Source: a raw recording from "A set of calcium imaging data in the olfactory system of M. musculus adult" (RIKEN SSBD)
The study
In vivo two-photon calcium imaging at several levels of the adult mouse olfactory system, comparing activity during nasal airflow and during odors at several dilutions.

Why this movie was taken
It is one trial of a concentration series that includes valeraldehyde and benzaldehyde at 1:100 and 1:900 and a blank. This is the valeraldehyde 1:900 trial (read from the file label) in a tracheotomized mouse with artificial sniffing, about one cycle per 0.6 s (inferred). GCaMP3 reports calcium in mitral/tufted cells of the olfactory bulb, probably their dendrites in glomeruli (inferred); nothing is labelled in the frames. Both panels show the same 501 x 24 µm strip, 0.66 µm per displayed pixel. Top: fluorescence in gray, fixed contrast, lightly smoothed. Bottom: dF/F against the mean of 48-53 s, blurred by 4 µm: black no change, red +30%, yellow +80%, white +150% or more, blue -25%, cyan -50%. The 198 frames, 0.111 s apart, are each the mean of 3 scans and cover 48.0-69.8 s of a 73 s recording. Odor and sniff times are not recorded; odor onset is estimated at about 55 s. Motion and bleaching are not corrected, and detector offset is not subtracted.

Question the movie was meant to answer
Does mitral/tufted cell calcium change during this odor trial and, if so, where along the strip, when, in which direction, and with what time course?

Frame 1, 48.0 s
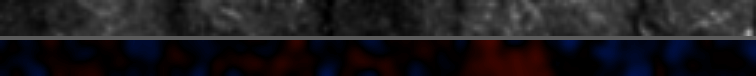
Mitral and tufted cells are the output neurons of the olfactory bulb. Each usually sends one apical dendrite into a single glomerulus, where it receives glutamate from the axons of olfactory sensory neurons that all express the same odorant receptor. Depolarization and spiking open calcium channels, and GCaMP3 reports the resulting calcium rise, smoothed over hundreds of milliseconds. Periglomerular and other local interneurons inhibit these dendrites, so an odor can raise calcium in some glomeruli and lower it in others. Because the trachea is bypassed, artificial sniffs set nasal airflow independently of breathing; in other work, airflow alone drives sensory neurons mechanically [PMC8007577]. Dilute valeraldehyde will test which units respond beyond that drive.

The labelled tissue forms finely textured domains, roughly 65-105 µm wide and several separated by darker gaps, as expected for dendritic tufts in neighboring glomeruli, though somata cannot be excluded. The network is probably at its pre-odor resting state, but it is not silent: one domain, about three-fifths to nearly three-quarters of the way along the strip, sits about 5% above its baseline mean. Its coherence across a glomerulus-sized territory suggests sniff-driven or spontaneous shared input, though one frame cannot separate these. Elsewhere, small patches of both signs are mostly within noise.

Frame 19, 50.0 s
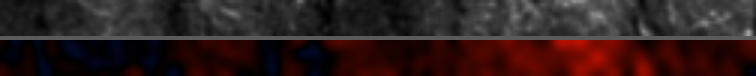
Before the estimated odor onset, mitral and tufted cells are already fluctuating in glomerulus-sized groups, each with its own timing. The domain noted earlier does not hold its raised calcium. It swings between about +14% and -8%, rising again every 0.6 s or so, at the inferred sniff cycle, so airflow-driven sensory input is a likely cause, though a few cycles cannot prove it.

Its neighbor toward the far end stays low at first, then climbs at 50.0 s to about +15% on average and above +20% in its brightest part, the largest rise so far, while weaker increases spread over much of the strip except the first quarter. Another domain, about one-quarter to two-fifths along, dips to about -8%, rises to +7% and dips again on a different schedule. Sharp changes at domain borders suggest that cells within a glomerulus share input, probably with local inhibition shaping the troughs. Tissue motion poorly explains these opposite signs. Any odor response must exceed this ongoing activity.

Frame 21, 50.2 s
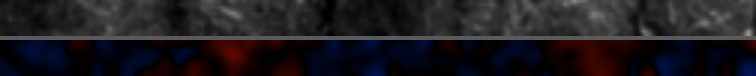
The widespread pre-odor calcium rise is ending, but mitral and tufted cells in different glomerulus-sized groups leave it at different times. The domain that peaked at 50.0 s, at about 72-85% along the strip, falls from about +15% to +10% within 0.1 s and keeps only about +4%, more in one patch, by 50.2 s. The middle of the strip and the far end fall to or slightly below their means. The domain at one-quarter to two-fifths instead strengthens slightly as these fall, to about +6% at 50.1 s, and then stays raised mainly in its nearer half. This lag of about 0.1 s fits the same airflow pulse reaching glomeruli with different receptor sensitivity or local inhibition, though that is a guess from one small event.

The drop takes only 0.2 s, fast for GCaMP3, which in other work usually decays over several hundred milliseconds. Small axial tissue movement could therefore contribute, but the first quarter of the strip barely changes and the dendritic texture stays in register, so movement is probably not the main cause.

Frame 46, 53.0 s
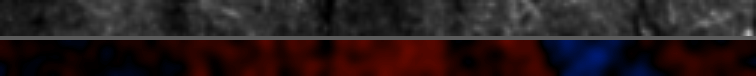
Before the estimated odor onset, mitral and tufted cells keep fluctuating in glomerulus-sized groups, and the groups differ in rhythm. The domain at about 60-72% along the strip keeps pulsing once per sniff cycle: troughs of about -11 to -13% at 51.5, 52.1 and 52.6 s alternate with returns to near or above its mean, and it stands at +5% by 53.0 s. Airflow-driven input explains this regular rhythm well. Its neighbor toward the far end hardly follows it, drifting more slowly to about -8% at 52.9 s, with a sharp shared border.

Two domains also produce larger single events: the middle of the strip rises to about +15% at 51.8 s, and the domain at one-quarter to two-fifths then climbs from -8% at 51.2 s to about +19% at 52.3 s, the largest pre-odor rise so far.

Such independence points to separate glomerular inputs, possibly shaped by local inhibition, and is hard to explain by tissue motion. The large events do not recur each cycle, so spontaneous input probably adds to the airflow drive. None of this is evidence of an odor response.

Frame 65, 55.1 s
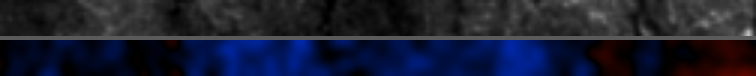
Mitral and tufted cells shift toward slightly lower calcium as the estimated odor onset approaches, but the decline differs between glomerulus-sized groups. The domain at one-quarter to two-fifths along the strip, above its mean at 53.0 s, averages about 5% below it from 53.6 s, touches its mean at 54.2 s and reaches about -11% by 55.1 s. The middle domain still pulses up to +7% at 53.6 s, and the domain at 60-72% recovers to +5% at 54.8 s, then drops to about -11% at 55.1 s as the far end rises to about +3%.

The first quarter stays near its mean, so uniform bleaching poorly explains the decline. Reduced sensory drive or stronger local inhibition may contribute, though slow axial drift could too, and at 60-72% the last drop is an ordinary between-sniff trough.

The lowering begins before 55 s, the onset is only estimated, and the far-end rise is within earlier fluctuations, so neither is yet evidence of a valeraldehyde response.

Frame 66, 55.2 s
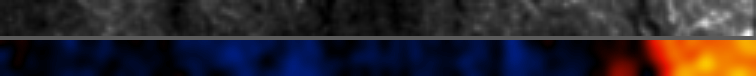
Mitral and tufted cells in the far-end domain, roughly the last 14% of the strip, abruptly take on a large calcium load, the first change here that looks like a valeraldehyde response. Their calcium goes from at most about +15% to roughly +50-75% in 0.11 s, more than twice any earlier fluctuation. The same dendritic texture brightens in place and the rise stops sharply at the domain's near border, so tissue motion is a poor explanation. Such speed and uniformity suggest that sensory neurons sharing one valeraldehyde-sensitive receptor fired together, probably on the first odor-laden sniff, driving a synchronous burst in one glomerulus's output cells.

A small patch just across the border rises to about +20-25%, within the earlier range. Domains from one-quarter to about 70% along stay below their means, slightly less so than before, so new odor-evoked inhibition is not evident. The faint far-end rise at 55.1 s, which I treated as ordinary fluctuation, was probably the start of this response.

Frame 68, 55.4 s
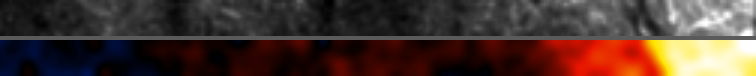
Mitral and tufted cells of a second domain, at about 72-85% along the strip, now join the response. At 55.3 s only the part nearest the far end is clearly raised, to roughly +20%; by 55.4 s nearly the whole domain is at about +20-40%, the first time it exceeds its earlier fluctuations. This surge comes as the far-end domain's rise slows, from about +105% to +125%, so scattered light from that brighter neighbor cannot be the main cause. The lag of about 0.2 s and smaller size probably reflect receptors less sensitive to valeraldehyde, whose sensory neurons fire later and more weakly, although local inhibition could also delay them.

In the far-end domain, the slowing rise could mean that its input burst is waning or that inhibition is building. From about one-quarter to 70% along, cells recover from below their means to about +5%, within the earlier range and probably airflow drive, while the first 15% stays slightly low.

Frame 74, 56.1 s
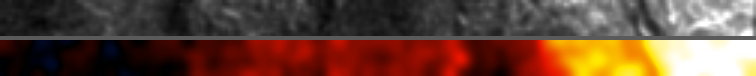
Mitral and tufted cells in the two responding domains now build calcium in steps, as expected if each odor-laden sniff adds a burst of sensory input before the last has decayed. The second domain, at about 72-85% along the strip, reaches roughly +46% at 55.5-55.6 s, slips to about +37% by 55.9 s, then climbs to nearly +70% by 56.1 s. These rises are about 0.6 s apart, the inferred sniff cycle.

The far-end domain dips slightly to about +120% at 55.5 s, then reaches +150% at 55.7 s and crests near +165% at 55.9-56.0 s, rising while the second is slipping, so it again leads, perhaps because its more sensitive receptors fire earlier in the sniff. The slowing at 55.4 s was therefore the end of one sniff's burst, not a lasting decline.

From about one-quarter to 60% along, cells dip at 55.7 s and recover to about +15%, and those at 60-70% rise with them to about +10%. All of this resembles the pre-odor airflow rhythm, so odor-evoked inhibition at 60-70% is not evident.

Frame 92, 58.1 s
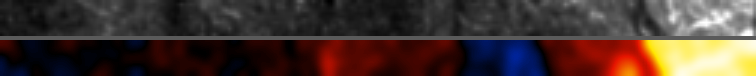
The two responding mitral/tufted groups now separate: the domain at about 72-85% along the strip loses most of its response, while the far-end domain stays strongly driven. In the former, calcium falls from about +70% to +20% over 2 s, partly renewed at 56.7 and 57.2 s, and only a small patch near the far-end border stays higher. Far-end cells pulse every 0.6 s, with peaks sliding from about +165% to +155% and troughs from about +130% to +115%, consistent with continuing sniff-locked input.

Adaptation of its sensory neurons or growing inhibition could weaken the second domain. Falling odor concentration could also do so, sparing more sensitive far-end receptors.

Cells at 62-71% reach about -10% at 57.4-57.5 and 58.1 s, recovering between, which matches their pre-odor sniff troughs, so odor-recruited inhibition is not needed. The middle domain, at 43-61%, pulses between about +7% and +26% and stays raised throughout, outlasting its neighbor at 25-42%. In the blank trial of the same series its average is only a few percent over these seconds, so a weak odor response is more likely than airflow drive alone.

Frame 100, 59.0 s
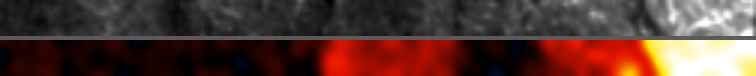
Mitral and tufted cells of the domain at about 72-85% along the strip are driven again, so their response has weakened but is not silenced. From about +21% at 58.2-58.4 s they reach roughly +35% at 58.6 s, above their pre-odor range, then fall to about +27% by 59.0 s. Steady adaptation or falling odor concentration alone would not predict this rebound.

The domain peaks as far-end cells reach a trough near +110%, between surges to about +150% at 58.3 s and +145% at 58.8 s. Its different timing rules out spill-over light as the main cause and suggests later input within the sniff, as at response onset, perhaps with release from inhibition, though a slower spontaneous event is also possible.

The middle domain climbs from about +4% at 58.7 s to +22% at 59.0 s, filling its territory sharply; this is one sniff pulse riding on a raised average, as expected for a weak odor response added to the airflow rhythm. Cells at 62-71% return near their mean at 58.4 and 59.0 s, so any inhibition there is intermittent.

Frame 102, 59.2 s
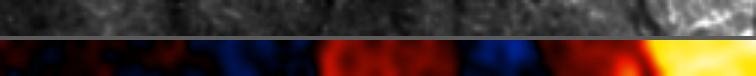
Mitral and tufted cells across most of the strip are losing calcium together, probably in the trough between artificial sniffs, when sensory input wanes. Far-end cells fall from about +140% to +103% in 0.2 s, one sniff cycle after their trough at 58.6 s. The domain at 72-85% slips to about +17%, keeping its stronger patch by the far-end border. Because both responding domains now fall together, the "different timing" I described is better read as a phase offset than strict alternation.

The middle domain eases only to about +14%, while cells on both sides go slightly below their means: about -3% at 28-42% and -7% at 62-71%. This contrast further supports a weak odor response there rather than airflow drive alone. The flanking dips could reflect lateral inhibition, but they are no deeper than pre-odor troughs, and slight axial tissue movement could contribute to the shared drop.

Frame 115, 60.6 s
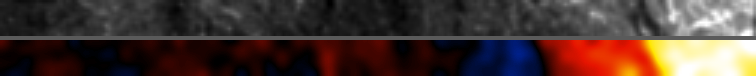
Mitral and tufted cells at about 72-85% along the strip rise again, while the far-end domain stays strongly active. The former sink to roughly +12% by 59.8 s, recover to about +20-23% at 60.1-60.4 s, and reach about +32% by 60.6 s across nearly the whole domain. This second rebound is not clearly an odor effect: in the blank trial of the same series the same domain rises to nearly the same level at this moment, so a slow spontaneous or airflow-related drive may explain much of it.

Far-end cells keep pulsing at the sniff cycle, peaking near +140% at 59.5 and 60.1 s, dropping to about +98% at 60.4 s and returning to +134% within 0.2 s, so both domains now rise together.

The middle domain swings from about +16% at 59.6 s to +3% at 60.0 s, +12% at 60.2 s and near its mean at 60.4 s, except a strip at its near edge. Its average is lower than before but still positive, so the weak response there is fading rather than gone.

Cells at 62-71% touch their mean at 59.5 and 60.2 s and fall to about -10% at 60.4-60.5 s. This fits weak lateral inhibition, but also their pre-odor troughs.

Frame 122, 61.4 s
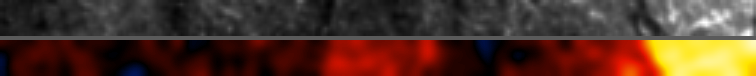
Mitral and tufted cells in the far-end domain keep responding to every sniff, but each burst now brings them less calcium, suggesting that their valeraldehyde drive is weakening. They fall from about +140% at 60.7 s to +102% at 61.0 s, rise on schedule to about +125% at 61.2 s, and are back at +102% by 61.4 s. The domain at 72-85% declines from +35% at 60.7 s to about +20%, with a small rebound at 61.2 s.

Middle-domain cells rise to +14% at 60.8 s, fall to about +3% at 61.1-61.2 s, and reach +18% by 61.4 s, one sniff cycle later. They crest as far-end cells are already falling, so the far-end domain runs more than 0.1 s ahead within the sniff. Falling odor concentration or sensory adaptation could explain the smaller far-end burst.

Cells at 62-71% reach about -15% at 61.1 s, marginally their deepest trough so far, then return near their mean. Because the trough deepens as their neighbor weakens, simple inhibition scaling with that neighbor's activity fits poorly.

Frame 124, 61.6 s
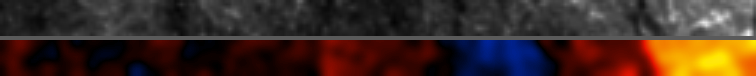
Mitral and tufted cells in the far-end domain enter their deepest between-sniff trough since the response built up, which strengthens the view that their valeraldehyde drive is waning. Their signal falls from about +102% at 61.4 s to +77% and then +66% by 61.6 s, 0.6 s after the previous trough near +102%. In the other odor trials of this series, responding domains drop steeply between about 61.2 and 61.7 s, so odor delivery is probably ending now. A loss of about a third in 0.2 s is compatible with GCaMP3 decay after input weakens, so active inhibition is not required, though it may contribute.

The trough is shared: middle-domain cells slip from +18% to about +8%, and those at 72-85% ease from +18% to about +11%. Cells at roughly 60-72% drop from near their mean to about -10%, some 0.5 s after their last trough, so this dip is part of the sniff rhythm. Slight axial tissue movement could add to the common fall, but not to its sharp domain borders.

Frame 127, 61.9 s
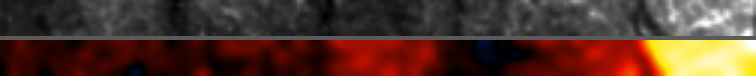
Mitral and tufted cells in the far-end domain receive another strong burst of input, so they still follow the sniff although their calcium is falling overall. Calcium climbs from about +66% to +87% in 0.1 s and to about +114% by 61.8-61.9 s. This peak comes about 0.6-0.7 s after the last one, near 61.2 s, and is lower than that peak of +125% and the earlier surges above +150%. A renewed burst of this size after odor delivery has probably ended suggests that some odor remains in the nose or that these cells stay sensitized to airflow; adaptation may also be lowering the peaks.

The far-end cells again lead. At 61.7 s they are already rising while cells at 60-72% sink to about -12% and middle-domain cells slip to about +4%. These recover afterward, to near their mean and about +17%, as cells at 72-85% reach about +20%. This order fits earlier recruitment of the most odor-sensitive glomerulus within a shared sniff, and tissue movement poorly explains the initial opposite signs.

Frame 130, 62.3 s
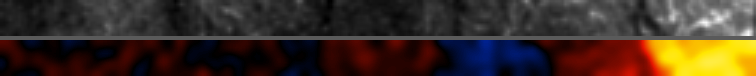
Mitral and tufted cells across most of the strip enter another between-sniff trough, about 0.6 s after the last, so the rhythmic input continues at its usual spacing. The far-end trough is slightly shallower than the one at 61.6 s, so their drive did not simply stop there.

Far-end cells again lead: they lose calcium fastest by 62.2 s, falling from about +114% to +75%, then turn slightly upward to +80% at 62.3 s while other domains keep dropping. The next burst may be starting there, but one frame cannot show it. Middle-domain cells hold at +17% until 62.1 s and slip to about +6%, while those at 72-85% peak near +22% at 62.1 s and ease to about +13%. In the blank trial the same domain stands as high at this time, so what remains there can no longer be assigned to valeraldehyde.

Cells at about 58-72% pass from near their mean to about -8%. Decay of an odor response cannot take them below baseline, so they probably lose ongoing airflow drive or receive inhibition; similar pre-odor troughs mean valeraldehyde need not be responsible.

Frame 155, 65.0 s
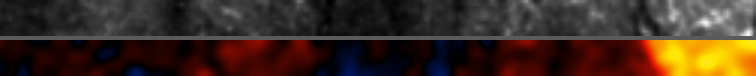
Mitral and tufted cells of the far-end domain still carry the valeraldehyde response, though each sniff now adds less. Their calcium pulses every 0.6 s, with peaks falling from about +117% at 62.5 s to +106% at 63.7 s and +85% at 64.9 s, and troughs from about +73% at 62.8 s to +54% at 64.6 s. The steady decline with preserved rhythm suggests weakening drive, from adaptation or clearing of residual odor, rather than interrupted sniffs.

Cells at 72-85% fade to within about 5% of their mean by 65.0 s, after a last rebound to about +18% at 63.5 s. Cells at 62-71% keep pulsing but at a higher level, between about -8% and +15%, and the part at 66-72% nears +20% at 63.2 s. Their average had been slightly negative, so they may have been released from weak odor-period suppression, but pre-odor averages drifted almost as much.

Middle-domain cells lose their raised average and fluctuate around their mean from about 62.8 s, while those at 28-42% pulse up to about +9%. The middle domain's weak response therefore ends about a second after the probable end of odor delivery; the rest looks like airflow-driven or spontaneous fluctuation.

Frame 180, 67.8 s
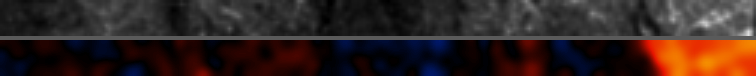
Mitral and tufted cells of the far-end domain now keep only a reduced valeraldehyde response, while cells elsewhere fluctuate around their means. Far-end calcium is still renewed by every sniff: peaks decline from about +75% at 65.5 s to +70% at 66.2-66.7 s and +60% at 67.4 s, and the troughs between them from about +40% at 65.3-65.8 s to +29% at 67.7 s. By 67.8 s the next burst has lifted it to +47%. Calcium that falls by nearly half within 0.3 s and is rebuilt each cycle cannot be a slowly decaying remnant of the indicator, so weaker sensory bursts continue, from lingering odor or from sensory neurons left more responsive to airflow.

Cells at 72-85% stay near or up to about 5% below their mean, so their response has effectively ended.

Cells at 60-72% swing from about +13% to -7% within 0.3 s, and those at 28-42% and in the middle domain show small changes of both signs. This resembles pre-odor activity rather than lasting odor-evoked inhibition.

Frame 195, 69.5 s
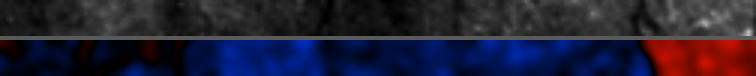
Mitral and tufted cells of the far-end domain approach baseline slowly while still pulsing at the inferred sniff rhythm. Their calcium peaks near +57% at 67.9 s and +50% at 68.5 and 69.1 s, with troughs deepening from about +25% at 68.3 and 68.8 s to +19% at 69.5 s, the lowest since the response began. Lingering odor or sensitized sensory neurons may sustain this remainder. Airflow drive probably contributes, because middle-domain cells and those at 61-72% rise and fall at the same rhythm, but airflow moved the far-end cells by only a few percent before odor.

The drop at 69.5 s is shared at 61-72%, which goes from about +8% to -10%, so slight axial movement could contribute. It cannot be the whole cause: the first quarter stays near its mean, while cells at 28-42% decline more steadily, from about +7% to -11%. Their decline could reflect slow inhibition, reduced drive or drift, and resembles their pre-odor fall, so a delayed odor effect is not established.

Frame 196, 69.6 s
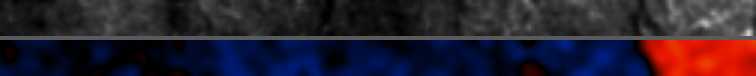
Mitral and tufted cells in the far-end domain are probably receiving another small burst of sensory input, so the valeraldehyde response is still fading in pulses rather than ending at the last trough. Their calcium climbs from about +19% to +31% in 0.11 s, across nearly the whole domain and up to its sharp near border. The rise begins about 0.4 s after the peak at 69.1 s, as expected for the upstroke of the next sniff, though one frame cannot show whether it continues. It still exceeds this domain's pre-odor range, so lingering odor or persistently sensitized drive probably adds to airflow.

Cells at 28-42% recover only from about -11% to -7%, and those at 61-72% from about -10% to -4%, while the middle and 72-85% domains stay 5-8% below their means. A shared return of tissue position could contribute, but the far-end cells again rise most, favoring renewed input there.

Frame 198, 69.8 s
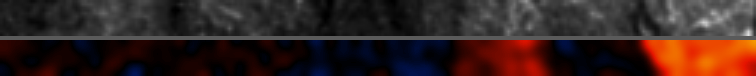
Mitral and tufted cells of the far-end domain complete the burst that began at 69.6 s. Their calcium rises from about +31% to +47% by 69.7 s and levels off near +43% at 69.8 s, about 0.6 s after the last peak, which again fits sniff-locked input. This peak is only slightly below the previous one near +51%, so the decline is slow: a small, pulsing response remains some 14 s after it began. The same cells are within about 1-2% of baseline at this time in the blank trial, so airflow alone does not explain it; lingering odor or a lasting gain in sensitivity to airflow probably does.

Cells at 60-72% rise in the same sniff, from about -4% to +11% in 0.11 s and to +15% at 69.8 s, still climbing as the far-end cells level off, up to a sharp border with the 72-85% domain, which only returns near its mean. Because middle-domain cells stay slightly low, shared tissue movement poorly explains the jump. It resembles their pre-odor swings, so airflow drive is the likelier cause, not a late valeraldehyde response.

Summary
Mitral and tufted cells collect sensory-neuron input in glomeruli, each serving one odorant receptor type, while local interneurons shape their output. Before odor, from 48 to 55 s, glomerulus-sized groups fluctuated between about -13% and +19%, several of them pulsing at 0.60 s, the inferred sniff cycle. At 55.2 s, far-end cells (last 14% of the strip) jumped to about +54%, then reached +150% by 55.7 s and about +165% at the crest. Cells at 72-85% joined about 0.2 s later, peaked near +70% at 56.1-56.2 s, faded with rebounds at 58.6 and 60.7 s, and were near or below their mean by about 65.5 s. Far-end calcium pulsed every 0.60 s without missing a cycle, because successive sniffs probably renewed the input. A deep trough at 61.6 s coincided with the probable end of odor delivery; afterward the pulses shrank over about 5-7 s and still reached +47% at 69.7 s. Middle cells (43-61%) pulsed up to +26% on an average raised by about 10% until about 62.5 s, while those at 60-72% swung both ways, much as before odor. Sensory adaptation, inhibition or falling odor concentration could explain the decline.

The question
Largely answered for this trial. Calcium clearly rises in the far-end domain from 55.2 s, stays high and pulsing at 59.2 and 62.3 s, and remains raised at 69.8 s. A weaker, delayed rise occurs at 72-85%, clear from 55.4 s and much reduced by 62.3 s. The abrupt onset, sharp borders, stable texture and size beyond pre-odor fluctuations make tissue motion a poor explanation. In the blank trial of the series the far-end domain averages only about +11% in the same window, and about +7 to +18% with benzaldehyde, against +130% here, so its large response is tied to valeraldehyde. The middle domain averages +11% against +2% in the blank, which supports a weak odor response. At 72-85%, the early peak far exceeds the blank, but the rise near 60.7 s does not. Decreases at 60-72% match pre-odor troughs in depth, so odor-evoked suppression is not established. Each condition is a single trial, odor timing is not recorded, and uncorrected detector offset, axial drift and bleaching make the percentages approximate.

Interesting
1. The far-end domain led its neighbor by about 0.2 s at onset, and its pulses came roughly 0.05 s earlier in the sniff cycle during odor than before it, returning most of the way by the end. In other work, higher odor concentration shortens sensory and mitral/tufted latency [PMC6306510], so receptor sensitivity may set this phase, though inhibition could too. Moderately sure of the order, less of the small phase shift. Test: compare dilutions with recorded sniff and odor times, and image sensory-axon calcium in the same glomeruli.

2. Far-end pulses persisted some 8 s past the probable end of odor, near 61.5 s. In the valeraldehyde 1:100 trial the same domain stays at about +80-100% to the end, and in the blank it is at baseline. Lingering odor or a lasting gain in airflow sensitivity could explain this. The persistence is clear; the cause is not. Test: measure odor clearance, and compare clean-air sniffs and pauses in sniffing before and after odor.

3. The blank was not flat: far-end cells pulsed up to about +21% between roughly 55.9 and 61.5 s, and cells at 72-85% reached +27% at 60.7 s. A change in airflow when the line switches, traces of odor in it, or spontaneous activity could do this. Low confidence from one trial. Test: repeat blanks with clean lines and recorded airflow.

